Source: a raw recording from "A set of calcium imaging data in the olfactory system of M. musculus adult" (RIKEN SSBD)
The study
In vivo two-photon GCaMP imaging follows activity at several levels of the adult mouse olfactory system (sensory neurons, their axon terminals in glomeruli, mitral/tufted cells), comparing nasal airflow with odors at several dilutions.

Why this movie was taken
It is one recording of an odor series, not chosen for its content. A living, tracheotomized mouse receives amyl acetate (1:100, from the file name) under artificial sniffing (one cycle per 0.6 s, inferred). GCaMP3, brighter when calcium rises, is in mitral/tufted cells; the signal is probably from their dendrites in glomeruli (inferred). Both panels show the same 509 x 509 µm field. Left: fluorescence. Right: dF/F against the 48-53 s mean, blurred by 4 µm: black no change, red +30%, yellow +80%, white +150% or more, blue -25%, cyan -50%. 88 frames, 0.429 s apart, 3-frame running mean, cover 39.9-77.3 s of an 81 s recording. Odor times are not recorded; onset near 55 s is inferred from sampled trials of the series. There is no motion or bleaching correction, detector offset is not subtracted, and single sniffs cannot be resolved; fast flicker or banding may be aliasing.

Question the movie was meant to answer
Does mitral/tufted cell calcium change around the odor period and, if so, where, when and in which direction?

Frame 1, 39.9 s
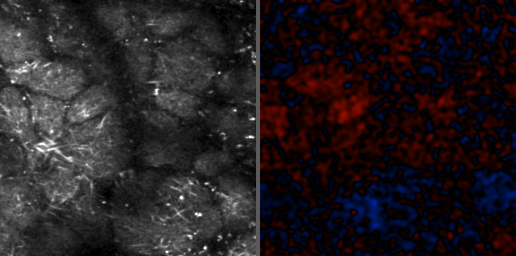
Each rounded, faintly fibrous territory is probably one glomerulus, filled with the apical dendritic tufts of the mitral and tufted cells that serve it. The bright strands are probably thicker dendrites, and the dim gaps are tissue with little GCaMP3, including a broad dark band that may be the shadow of a surface vessel.

From other work, sensory axons carrying the same odorant receptor converge on a glomerulus and release glutamate onto these tufts, while local interneurons hold back both the axon terminals and the tufts. An odor can therefore excite some glomeruli and suppress others. Airflow alone can also drive sensory neurons, some of which are mechanosensitive. Because the trachea is bypassed, the artificial sniff sets nasal flow independently of breathing, and amyl acetate will test what odor adds to that rhythm.

The network is probably still in its pre-odor state, and it is not silent or uniform. Several neighbouring glomeruli sit modestly above their 48–53 s calcium level, and part of a large glomerulus and its surroundings sit modestly below. The patches partly follow glomerular outlines, which suits sniff-coupled or spontaneous activity, but they also fall into bands along the scan, so aliasing of the sniff cycle could be shaping them.

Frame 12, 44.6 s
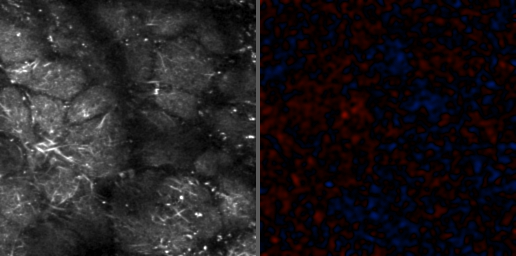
The mitral/tufted network stays in its unsettled baseline state, with no glomerulus switching to a sustained new calcium level. The raised calcium in the neighbouring glomeruli at 39.9 s, about 8–12% at most, is mostly gone by 40.8 s. Weaker rises then come and go in several places: the fibrous territory below the elongated glomerulus beside the dark band, the small round glomerulus below the thick dendrites (about 7% at 43.3 s), and the elongated one itself, where about 6% is present at 44.2–44.6 s. GCaMP3 signals typically fade over several hundred milliseconds, so the quick loss suits a brief burst of synaptic drive ending, though aliased sniff cycles could look the same, and the first average probably pools fewer scans, which leaves single-scan swings larger there.

The dim side of the large lower glomerulus and its surroundings more often sit a few percent below the 48–53 s level, probably slow fluctuation, since the tissue keeps its position. A weak arc bordering a small glomerulus at 40.8–41.6 s could be dendritic activity.

These small, reversible fluctuations are the background that an odor response must exceed and outlast.

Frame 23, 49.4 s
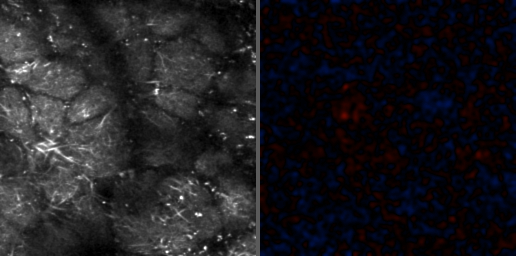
The mitral/tufted network is still at baseline, but its glomeruli fluctuate separately. The large glomerulus across the dark band from the elongated one rises by about 5% at 45.5 s, stays there to 47.2 s and is back at reference by 48.1 s. Much of its territory brightens together, as expected if its tufts share sensory input and excite one another.

The smaller glomerulus just below sits a few percent under its reference level from 43.3 to 46.8 s, recovers, then dips again at 49.4 s. Inhibition from the larger neighbour is tempting, but the dip precedes that rise and returns without it, so a separate change in sensory drive or local inhibition is at least as likely. The elongated glomerulus also shows its faint rise again.

The quieter map from 48 s is partly built in, because these frames help define the reference, so it does not show that the network has calmed. Nothing yet resembles a sustained odor response.

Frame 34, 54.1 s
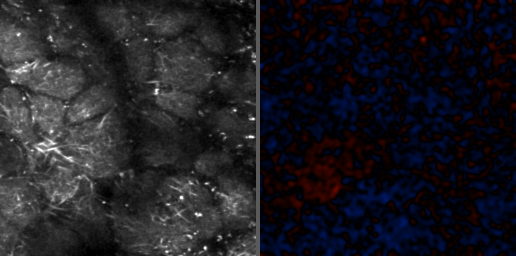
The mitral/tufted network is still within its baseline range. Calcium in the small round glomerulus just below the thick bright dendrites rises faintly and patchily at 52.4 and 53.2 s and fills most of it by 54.1 s, but only by about 5%. It reached about 7% at 43.3 s, so this is more likely another fluctuation than early odor input, even though onset is inferred near 55 s.

Some of the unrest is rhythmic. The elongated glomerulus beside the dark band keeps reversing, up at 49.4 s, down at 51.1 s, weakly up at 51.9 s, then down again at 54.1 s. Since about 41 s it has shared a beat of about 1.5 s with the oval glomerulus above the wedge, the wedge's field-edge neighbour, the smaller glomerulus across the dark band and the lower corner. A 0.43 s scan would make just that beat out of a 0.6 s sniff, so airflow is probably driving these tufts on each sniff, while the small round and large lower glomeruli hardly follow it. In other work, airflow evoked sensory-axon responses in about half of all glomeruli [PMC13116878].

At 54.1 s the dim side of the large lower glomerulus and its surroundings fall a few percent below reference, a diffuse loss that ignores glomerular borders and is too small to call inhibition.

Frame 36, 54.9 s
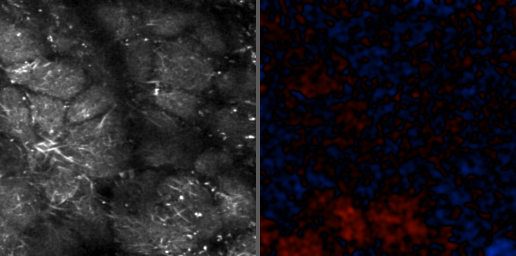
The small round glomerulus loses its weak rise by 54.5 s, as expected of a fluctuation rather than the start of an odor response.

By 54.9 s a broader rise appears in the dim side of the large lower glomerulus and the darker tissue beside it. These areas were slightly below reference at 54.5 s. The reversal weakens lasting inhibition or steady focus drift as the cause of that dip. This could be the first odor-driven excitation of mitral/tufted tufts, given the inferred onset near 55 s, with some signal probably from out-of-focus dendrites. But the rise is only about 5%, crosses glomerular borders and forms a band along the scan. An onset partway through a scan, folded in by the running mean, would give such a band, and so could sniff aliasing.

The oval glomerulus above the wedge rises by about 3%, within its baseline ripple. The lower corner beyond the large glomerulus stays 6–8% below reference at 54.5 and 54.9 s, perhaps from local suppression, but the running mean makes these frames overlap.

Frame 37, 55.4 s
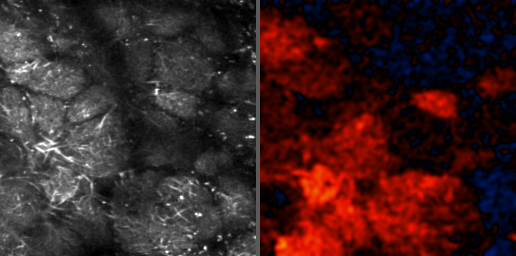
Mitral/tufted cells now enter a much larger excitation, probably the start of the amyl acetate response. Within one frame, calcium climbs across many glomeruli, past about 30% in the small round glomerulus below the thick dendrites, while the tissue stays in place. The large lower glomerulus, the fibrous territory and the upper corner glomerulus rise too. Odor-activated sensory axons probably release glutamate onto these tufts, and coupling among sister cells may spread the drive within each glomerulus.

The pattern is selective. Across the dark band, the smaller glomerulus brightens nearly to its border while its large neighbour stays near or slightly below reference, as expected if they receive different receptor inputs. The slight dips there and near the opposite edge could be inhibition, but remain within baseline fluctuation.

The weak 54.9 s rise now looks more like this response's leading edge than aliasing, although the running mean blurs its onset. Persistence must still separate odor drive from a brief burst.

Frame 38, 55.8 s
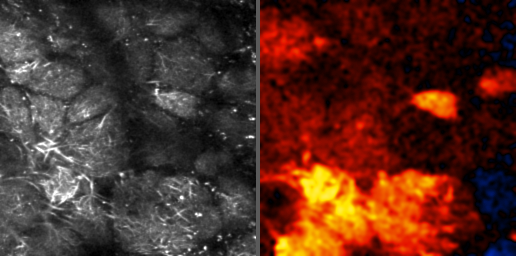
Mitral/tufted excitation now deepens and separates by glomerulus, strengthening the case for an amyl acetate response. Calcium in the small round glomerulus passes about 80%, and its looping dendrites brighten with it. The large lower glomerulus and the tissue between them climb well past 30%, and raw GCaMP3 fluorescence rises without a shift in structure. Continued glutamate release from strongly activated sensory axons probably drives this, although the running mean stretches a sudden onset into a ramp.

The small glomerulus across the dark band and one near the field edge also strengthen, to about 55% and 25%. The upper corner glomerulus and the fibrous territory instead hold near 20–25%. The running mean would give that flat top to a burst confined to about one scan, so their drive may already be over while the strong responders keep theirs, through different receptor input or early local inhibition.

The large glomerulus across the dark band returns to near or slightly above reference, which weakens inhibition as the cause of its dip. Tissue beyond the large lower glomerulus remains below reference, as it has since 54.5 s, making it the better candidate for suppression.

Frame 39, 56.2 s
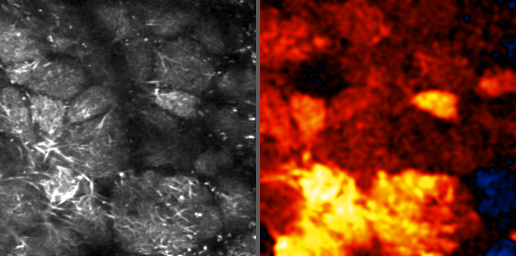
Amyl acetate excitation probably now recruits a second set of glomeruli while the first set strengthens. The wedge-shaped glomerulus above the thick dendrites, only weakly raised at 55.8 s, passes about 45% and fills to its border, and its neighbour at the field edge rises less. Allowing for the running mean, they start about one scan later than the first set, which may reflect lower-affinity receptors or slower inhibition release, although sniff-phase sampling could also stagger onsets. The small round glomerulus reaches about 115%, while the large lower one and the small one across the dark band reach about 80% in places, so drive is still outpacing calcium clearance.

The oval glomerulus just above the wedge does the opposite, losing its weak rise and falling to about its reference level across most of its outline. Inhibition by local interneurons that active neighbours recruit could do this, but so could the end of a brief burst. The fibrous territory also eases slightly, whereas tissue beyond the large lower glomerulus stays below reference.

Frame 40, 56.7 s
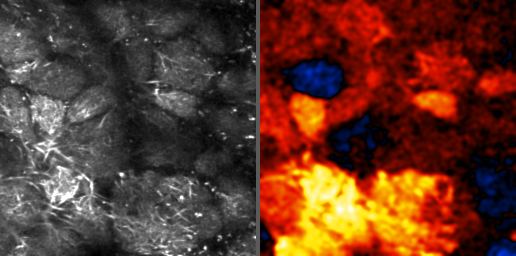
The network now shows its clearest suppression: mitral/tufted calcium in the oval glomerulus falls about 10% below its pre-odor level across nearly its whole outline. The adjoining wedge-shaped glomerulus keeps rising, so dimming of the whole field cannot explain the loss, and its fit to one glomerular border argues against scan banding. The oval carried a sniff-linked ripple before the odor, so it probably had airflow-driven activity to lose. Odor-recruited interneurons could inhibit its tufts or its sensory axon terminals. Loss of glutamate drive is the better guess, because in other work suppressed mitral/tufted calcium almost always came with a suppressed glutamate signal [PMC8059884]. Part of the fibrous territory also dips below reference, but more weakly and patchily.

Excitation is diverging too. The large glomerulus across the dark band, until 55.8 s near reference, rises to about 23%, while its smaller neighbour slips from its peak. Delayed recruitment beside early decline could reflect different receptor input, adaptation or inhibition, though sniff-phase sampling could contribute. The strongly driven lower glomeruli hold high calcium, so this is no longer a brief burst.

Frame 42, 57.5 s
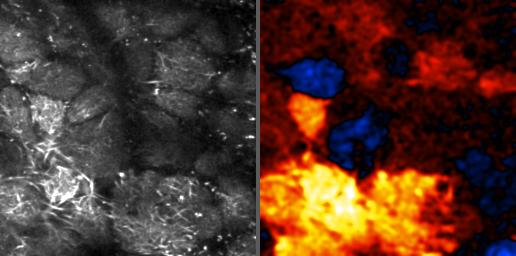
The amyl acetate response is sorting into brief, sustained and suppressed glomeruli. Mitral/tufted calcium in the small glomerulus across the dark band collapses to about 17% by 57.1 s and near reference by 57.5 s, while its large neighbour stays raised at about 20%. The running mean stretches events, so this excitation probably lasted two or three scans, about one or two sniffs, perhaps cut short by adaptation or inhibition; sniff-phase sampling could exaggerate the contrast.

The wedge and the strongly driven lower glomeruli hold high calcium, and the lower glomerulus at the field edge keeps climbing, to about 60%, so their sensory drive probably continues.

Suppression meanwhile deepens and spreads through the fibrous territory, sparing a patch near its lower side, and the oval stays about 12% below its pre-odor level. Persistence over these frames favours an odor-driven loss of activity, through inhibition or reduced glutamate release, over fluctuation in both. The elongated glomerulus between them loses its rise, and a small one beside the dark band dips faintly, too little yet to call suppression.

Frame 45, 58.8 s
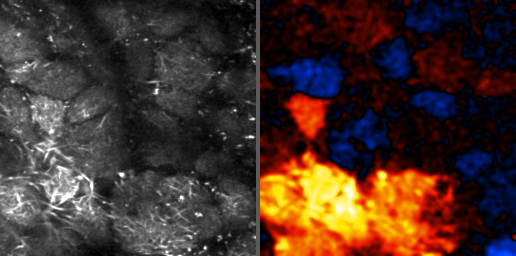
Inhibition or loss of drive now reaches more glomeruli while amyl acetate excitation narrows to the strongest responders. The smaller glomerulus across the dark band, excited until about 57 s, falls below its pre-odor level by 58.4 s and further by 58.8 s, to about -10%. This biphasic course suits a brief sensory volley followed by interneuron inhibition of the tufts or their axon terminals, although adaptation could also remove its ongoing drive.

The lower corner falls furthest, to about -17%. The small glomerulus beside the dark band deepens steadily across its outline and now looks suppressed, and a small round one beside the large lower glomerulus drops by 58.0 s and stays low. A weak general decline may contribute, but these losses follow glomerular borders. Except for the one beside the dark band, they carried the sniff-linked ripple before the odor, as the oval did, so odor may be removing airflow-driven activity. The oval stays low, while the fibrous territory's suppression becomes patchier.

Calcium in the large glomerulus across the dark band and in the wedge fades gradually, the wedge staying above about 30%. The strongly driven lower glomeruli hold high calcium, so sensory input probably continues there.

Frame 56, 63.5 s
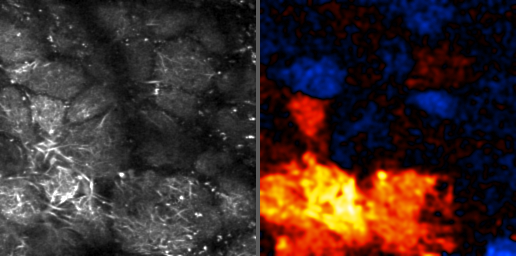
The amyl acetate response has settled into a slowly declining plateau that probably still follows each sniff. Mitral/tufted calcium in the strongest lower glomeruli eases but stays well above 30%, about 75% in the small round one and more in the dendrites beside it, while the wedge slips toward 30%. A ripple of about 3–5% now rides on these glomeruli and on the wedge, repeating every 1.5 s, the beat a 0.43 s scan would make of a 0.6 s sniff. The running mean hides most of its true size. Before the odor the small round and large lower glomeruli hardly had it, so odor-bearing sniffs probably keep driving them, with gradual adaptation or growing inhibition.

Suppression separates by duration. The oval and the smaller glomerulus across the dark band stay low, whereas the fibrous territory, the small glomerulus beside the dark band and the small round one beside the large lower glomerulus drift back toward reference. Inhibition there may be weakening, or background drive returning. Bleaching could contribute to the faint dips elsewhere, but not to these recoveries.

The dim territory between the smaller suppressed glomerulus and the large lower one rises by about 10% at 59.7–60.5 s and fades by 61.4 s, probably a brief spontaneous burst.

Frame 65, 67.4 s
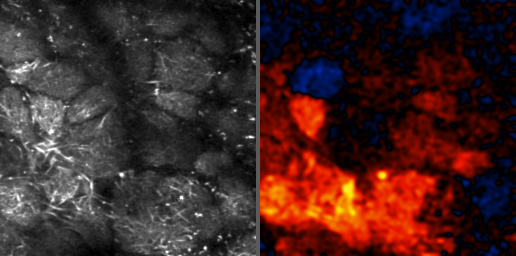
The amyl acetate plateau gives way to a network-wide switch, probably as the odor ends, though its offset is not recorded. Mitral/tufted calcium declines only slowly until 66.6 s; by 67.4 s the small round glomerulus drops from about 68% to 33% and the upper part of the large lower one from about 44% to 31%, while the looping dendrites keep more. Sensory drive has probably weakened there, with GCaMP3 and the running mean slowing the visible fall.

Other tufts rise at the same moment. The smaller glomerulus across the dark band flips from about 13% below reference to 15% above, the small round one beside the large lower glomerulus reaches about 20%, and the dim territory between them brightens. Release from odor-recruited inhibition, with rebound firing, could explain this; so could a delayed sensory input or changed sniff-phase sampling. Opposite changes in structures that stay in place argue against a field-wide focus shift.

The lower corner returns to near reference and the wedge and its field-edge neighbour rise by about 15%, but the oval stays suppressed, so its inhibition or lost drive outlasts that of the others.

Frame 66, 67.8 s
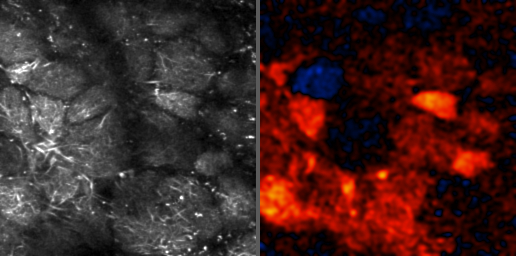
Odor drive to the strongest lower glomeruli has probably now largely stopped. Mitral/tufted calcium in the small round glomerulus falls to about 11% and in the large lower one to about 15%, half or less of their level one frame earlier, a pace that suits GCaMP3 fading once input ends. The looping dendrites stay higher in spots, and the lower glomerulus at the field edge keeps about 45%, perhaps through lingering sensory input or sister-cell excitation.

The smaller glomerulus across the dark band instead climbs to about 43% almost to its border, and its raw GCaMP3 fluorescence brightens. Release from inhibition alone might only restore its pre-odor level, so this overshoot suggests rebound firing or fresh sensory drive: a probable off-response. In other work, some interneurons around mouse glomeruli raise calcium at the offset of isoamyl acetate, later when the odor lasts longer [PMC3578271]. Sniff-phase sampling remains possible. The small round one beside the large lower glomerulus rises further, to about 32%.

The oval stays suppressed, and the fibrous territory dips faintly in patches, so recovery still differs among neighbours.

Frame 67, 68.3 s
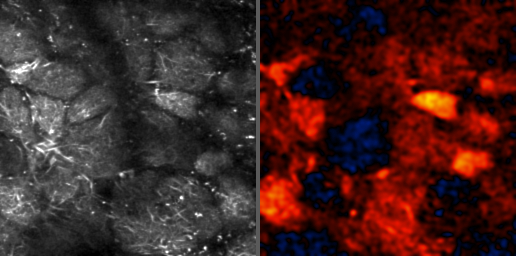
The small round glomerulus, one of the strongest amyl acetate responders, now swings from excitation to undershoot. Mitral/tufted calcium across much of its core falls up to about 6% below the pre-odor level by 68.3 s, while dendrites along its edge dim but stay raised. Clearance of odor-evoked calcium alone should stop at baseline, so ongoing activity has probably been lost too: through after-hyperpolarization, lingering interneuron inhibition or fatigued sensory axons. The large lower glomerulus levels off near 15% without undershooting, and the one at the field edge eases only slightly, so termination differs by glomerulus.

The fibrous territory's faint, patchy dip deepens across most of its outline, a second suppression after its recovery during the odor. Inhibition recruited at offset could cause this, though sniff-phase sampling remains possible. The oval instead starts recovering, its dip breaking into patches.

The probable off-response persists and widens: the smaller glomerulus across the dark band climbs to about 55%, the small round one beside the large lower glomerulus to about 40%, and two near the opposite edge pass 20%. These opposing changes argue against a uniform field-wide drift.

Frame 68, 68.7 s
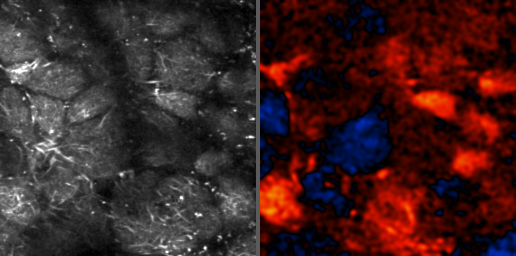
The network's post-odor suppression now consolidates and spreads, while the probable off-response starts to wane. Mitral/tufted calcium in the fibrous territory falls to about 8% below its pre-odor level and fills its outline more evenly, and undershoot extends through more of the small round glomerulus, with only a few dendrites still raised. The wedge loses most of its remaining excitation, and its neighbour at the field edge drops abruptly from about 10% above its pre-odor level to 10% below. This neighbour was excited only briefly at odor onset and again at the probable offset, so it may be swinging from a short off-response into suppression, through lost sensory drive, after-hyperpolarization or interneuron inhibition.

Across the dark band, the smaller glomerulus slips from about 55% to 37%, so its off-response looks transient, a burst rather than a new sustained drive. A glomerulus near the opposite edge rises further, to about 28%, perhaps through disinhibition, although sniff-phase sampling remains possible.

The lower glomerulus at the field edge holds near 40%, suggesting lingering input, while the oval nearly regains reference. Recovery thus still follows individual glomeruli.

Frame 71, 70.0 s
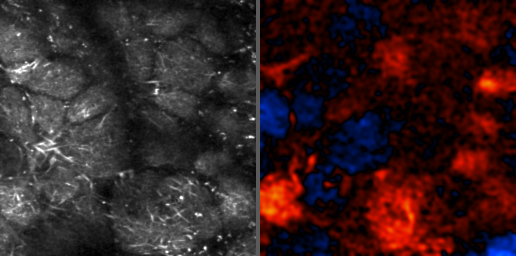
The off-response in the smaller glomerulus across the dark band ends: its mitral/tufted calcium falls from above 30% to about 16% by 69.1 s and is near reference by 70.0 s. Such a fast loss suits a short burst of rebound firing or sensory drive followed by GCaMP3 fading. The small round one beside the large lower glomerulus holds about 30% until 69.6 s and only then eases, so a single shared off-signal of fixed duration is unlikely.

The wedge now undershoots, falling about 5% below its pre-odor level by 70.0 s, after its field-edge neighbour, which stays low. Lost sensory drive, after-hyperpolarization or interneuron inhibition could each explain this. Suppression of the fibrous territory begins to lift and break up, while the lower corner dips again, as deeply as during the odor.

The large lower glomerulus, level near 15% since 67.8 s, rises slightly, and the lower one at the field edge stays near 40%, suggesting lingering or renewed input, though sniff-phase sampling remains possible. The oval slips about 3% at 69.6 s and regains reference, no more than its baseline fluctuation.

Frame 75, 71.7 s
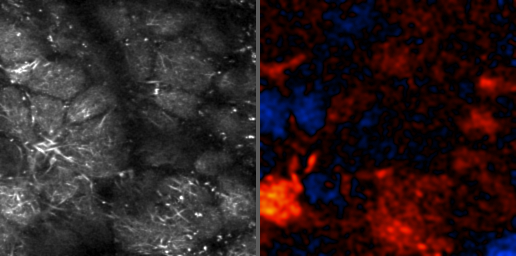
Mitral/tufted activity is returning toward baseline at different speeds in different glomeruli. The fibrous territory's second suppression holds until 70.9 s, thins by 71.3 s and is nearly gone by 71.7 s, so inhibition there is probably lifting or background drive returning.

The wedge goes the other way: its undershoot fills its outline by 70.9 s and persists at about -9%, as does its field-edge neighbour's. The small round glomerulus also keeps its core undershoot while nearby looping dendrites stay raised, which suggests that those dendrites belong partly to other, still active cells. The oval dips by about 3% at 70.9 s and recovers, a reversal small enough to be its sniff-linked ripple.

The large lower glomerulus declines again to about 12%, which makes renewed input at 70.0 s less likely. The field-edge one barely changes, so local drive probably lingers.

The small round one beside the large glomerulus keeps about 15–20% through 71.3 s, then drops below 10%. Its probable off-response therefore has a tall first phase and a weaker tail, about four seconds in all, clearly longer than the other.

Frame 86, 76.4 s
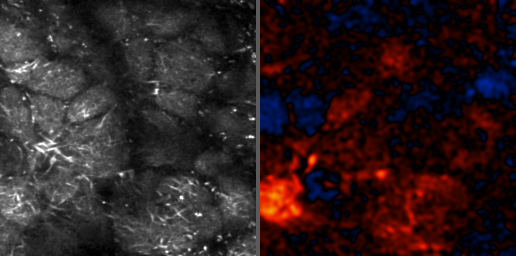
Nine seconds after the probable odor offset, mitral/tufted cells have only partly returned to baseline. Calcium in the lower glomerulus at the field edge barely fades and stays near 40%, far longer than GCaMP3 decay alone would allow. Since 70 s it has also kept a 1.5 s ripple about as large as during the odor, the beat expected from 0.6 s sniffs, so lingering odor or other sniff-driven sensory input probably sustains it, perhaps helped by sister-cell excitation; slow focus drift alone would not give that rhythm. The large lower glomerulus stays near 10%.

Undershoot also outlasts the odor. The wedge and its field-edge neighbour weaken slightly but remain low, while the small round glomerulus's core recovers to a broken crescent. The ripple has left the wedge and the small round one, so lost sensory drive fits, though persistent inhibition or after-hyperpolarization could add to it.

The elongated glomerulus ends about 11% above its pre-odor level across its outline. This may be disinhibition or its usual fluctuation.

A small glomerulus near the opposite edge reverses: raised at 71.7 s, it nears reference by 73.4 s and is below it from 73.9 s, deepening to about -9% at 76.4 s. Its slow, sustained loss suggests a late rise ending in inhibition or lost drive.

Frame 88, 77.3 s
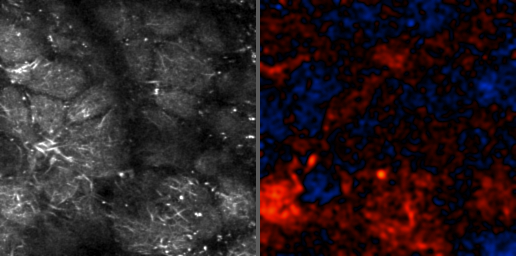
Mitral/tufted cells end the movie still off baseline, with slow after-effects and small fluctuations side by side. Calcium in the lower glomerulus at the field edge dips to about 29%, but it has swung between about 36 and 45% with the sniff beat, and the last average probably pools fewer scans, so this need not mean that its drive is ending. The large lower glomerulus keeps about 10%, with patchy excitation along a dendrite and in its lower part, while its upper side fades.

The small round glomerulus's core fills with undershoot again, to about -7%, so it has not recovered; lost drive, persistent inhibition or after-hyperpolarization is still probable. The wedge and its neighbour remain low, and the oval above them dips by about 4%.

The elongated glomerulus loses about half of its rise, which favours its usual fluctuation over disinhibition. At the opposite edge, the fibrous glomerulus beside the large lower one rises by about 8%, mainly at 77.3 s. Spontaneous or sniff-linked drive could explain this, as could aliasing, and the movie ends before persistence can be tested.

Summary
Odor receptor-specific sensory axons excite mitral/tufted tufts within glomeruli, while local interneurons inhibit both (known from other work). Until about 54.9 s, glomeruli only fluctuated weakly, some of them with the beat expected from aliased sniffs, so airflow probably drove them. At 55.4 s many rose together; by 58.8 s the excitation had narrowed to strong lower glomeruli (about 40–115% on average) and the wedge, while several others, including the oval above the wedge and the lower corner, had fallen about 5–17% below their pre-odor level. The strong excitation declined slowly until 66.6 s and carried the sniff beat, probably through sustained sniff-locked input with adaptation or growing inhibition. At 67.4 s, probably odor offset, the strongest responders dropped and other glomeruli rose. By 68.3 s the core of the small round glomerulus had undershot; the wedge followed by 70.0 s. At 77.3 s some glomeruli remained raised and others low.

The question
Largely answered. Calcium clearly changes, in both directions and glomerulus by glomerulus. Frames at 55.4–58.8 s show strong lower excitation, weaker or briefer excitation elsewhere, and suppression above the wedge, in the fibrous territory and across the dark band. Frames at 67.4–68.3 s show decay, undershoot and new rises. Two further trials of the same field repeat the onset and the switch near 67.4 s within about one frame and most of the pattern, which argues against spontaneous bursts or chance sniff sampling. The oval's suppression is weaker in the repeats (about 5–8%). Structures stay within about 0.2 µm, so movement in the image plane is not the cause, and opposite changes argue against focus drift or bleaching. The running mean blurs each transition by about one scan, and odor times are inferred. The pre-odor sniffs give an airflow baseline, but without an air-only or blank-odor trial amyl acetate cannot be proved to be the cause, and single sniffs appear only as an alias.

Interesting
1. Glomeruli with the strongest pre-odor sniff beat tended to be those suppressed or left unexcited by the odor; during the odor the beat was strongest in the excited ones. Odor may silence airflow-driven activity, perhaps by cutting glutamate input, as other work suggests [PMC8059884]. The trend is moderate (rank correlation about -0.45 in each of three trials) and has exceptions. Scan faster, with and without nasal airflow, and image glutamate.

2. The smaller glomerulus across the dark band is excited (55.4 s), suppressed (58.8 s), then excited to about 55% (68.3 s). The small round one beside the large lower glomerulus rises for about four seconds after 67.4 s; its earlier suppression is not consistent between trials. Rebound or delayed sensory input could explain these off-responses. I am confident in the sequence, not the cause. Vary odor duration and image sensory axon terminals simultaneously.

3. The lower field-edge glomerulus stays near 40% until the last second and keeps its sniff beat, while the small round one undershoots and has lost it. Lingering odor could sustain the first; lost drive, after-hyperpolarization or inhibition could explain the second. I am fairly sure that both last. Record longer with measured odor clearance, and block inhibition locally.

4. Looping dendrites beside the small round glomerulus remain raised while its core is low. They may belong to different cells, but I am unsure because of out-of-focus signal. Sparse labelling with volume imaging would test this.

